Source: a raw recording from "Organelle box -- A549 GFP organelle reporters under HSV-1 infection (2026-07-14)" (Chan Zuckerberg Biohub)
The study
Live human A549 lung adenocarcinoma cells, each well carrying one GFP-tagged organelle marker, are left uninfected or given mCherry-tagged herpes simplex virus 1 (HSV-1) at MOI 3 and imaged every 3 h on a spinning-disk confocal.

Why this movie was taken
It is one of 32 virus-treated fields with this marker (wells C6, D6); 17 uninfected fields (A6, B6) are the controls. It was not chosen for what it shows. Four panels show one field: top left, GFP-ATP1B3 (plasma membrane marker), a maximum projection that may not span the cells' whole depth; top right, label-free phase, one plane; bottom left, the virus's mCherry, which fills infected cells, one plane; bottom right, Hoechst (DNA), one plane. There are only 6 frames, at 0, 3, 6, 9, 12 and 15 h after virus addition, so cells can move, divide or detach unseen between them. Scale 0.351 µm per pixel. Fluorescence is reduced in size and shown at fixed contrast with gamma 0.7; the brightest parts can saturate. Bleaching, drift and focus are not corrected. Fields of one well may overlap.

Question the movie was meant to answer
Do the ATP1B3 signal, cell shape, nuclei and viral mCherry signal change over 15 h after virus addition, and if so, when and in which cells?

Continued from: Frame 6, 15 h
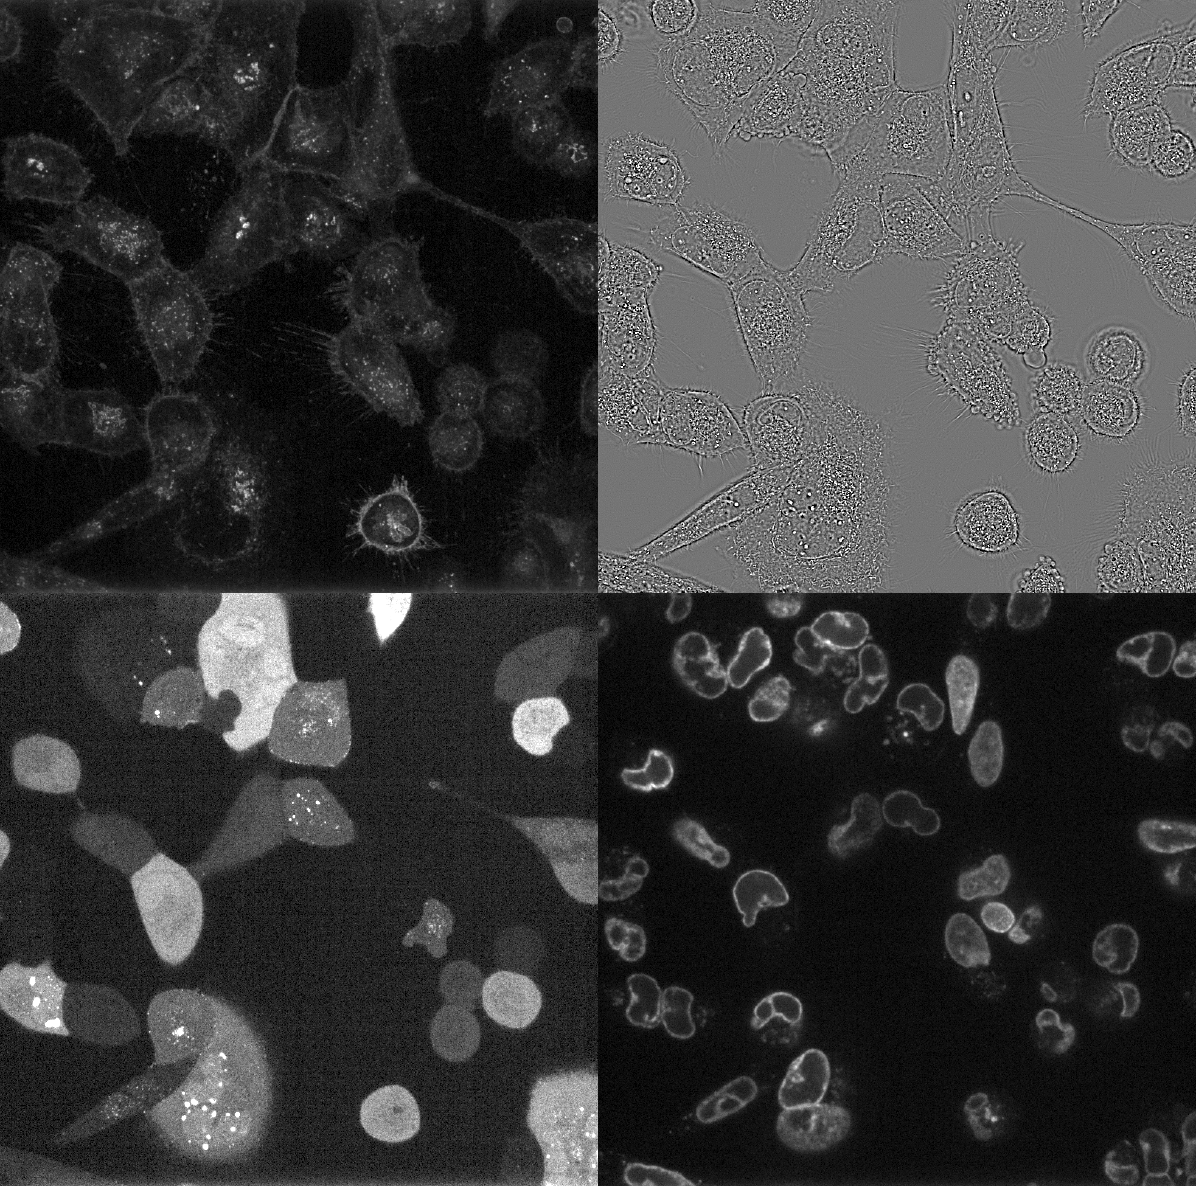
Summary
These A549 cells began as a spread, motile sheet with Na,K-ATPase subunit ATP1B3 at contacts, free surfaces and internal puncta. Viral mCherry stayed at background at 0 and 3 h. One cell entered mitosis at 3 h and probably divided by 6 h. The ATP1B3-brightest cell showed the first faint mCherry at 6 h; about ten cells were positive at 9 h and twenty at 12 h, with further recruitment by 15 h, so expression was strongly asynchronous.

ATP1B3 fell across the field from about 60% of its starting total at 6 h to 40%, 23% and 16% at 9, 12 and 15 h, while the remainder gathered into internal clusters in several cells. The fall began before most cells showed mCherry. From 9 h about half or more of the nuclei had DNA edges brighter than their interiors, and many had thin rims or crescents. HSV-1 replication compartments are known to displace chromatin [PMC6832731], the likeliest explanation, though no viral-DNA marker confirms it. The sheet also pulled apart: cells withdrew onto retraction fibres by 9 h, some blebbed at 12 h, and several were round at 15 h, while other infected cells stayed flat.

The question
Yes, all four change. mCherry rises cell by cell, faint at 6 h and obvious at 9–15 h. ATP1B3 is lost from 6 h in mCherry-positive and mCherry-negative cells alike. Four uninfected fields kept about 88–129% of their ATP1B3, and a second infected field, from another well, fell to 13%, so bleaching alone is not the cause; lost spread area, reduced synthesis and degradation could all contribute. Nuclear rims also accompany virus exposure: at 9–15 h 50–65% of nuclei in this field were edge-bright, against 0–12% in uninfected fields. They can precede detectable mCherry, as in the tethered cell at the right, rimmed at 12 h and clearly positive only at 15 h. Shape changes are strong from 9 h but track mCherry poorly, whereas uninfected cells closed their gaps. Negative cells may therefore carry undetected infection or respond to neighbours; mCherry cannot separate these.

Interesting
1. Two lower-right cells blebbed without clear mCherry at 12 h, then became smooth, round and weakly positive at 15 h. Blebbing may be a passing, reversible cortical response during slow infection. Moderately sure; image every 10 min with caspase and membrane-integrity reporters.

2. The flat cell's two nuclei were both hollow at 9 h, but at 12 and 15 h one has a sharp rim and the other is granular and filled. Nuclei sharing cytoplasm may progress independently. Low confidence, because focus or an overlapping neighbour could explain it; take z-stacks with a cytoplasmic label and ICP8 staining.

3. ATP1B3 clusters and mCherry puncta often occupy different places. In the flat cell at 9 h, mCherry puncta lie mostly within the nuclear outlines while most ATP1B3 puncta lie outside; at 15 h the upper-left compact cell has strong ATP1B3 clusters but smooth mCherry. Nuclear puncta may be sites where viral reporter protein accumulates, while ATP1B3 clusters are probably endosomal or lysosomal. Confident of the mismatch, unsure of the identities; stain capsid and ICP8 for the first, LAMP1, EEA1 and Golgi markers for the second, and block lysosomal acidification.

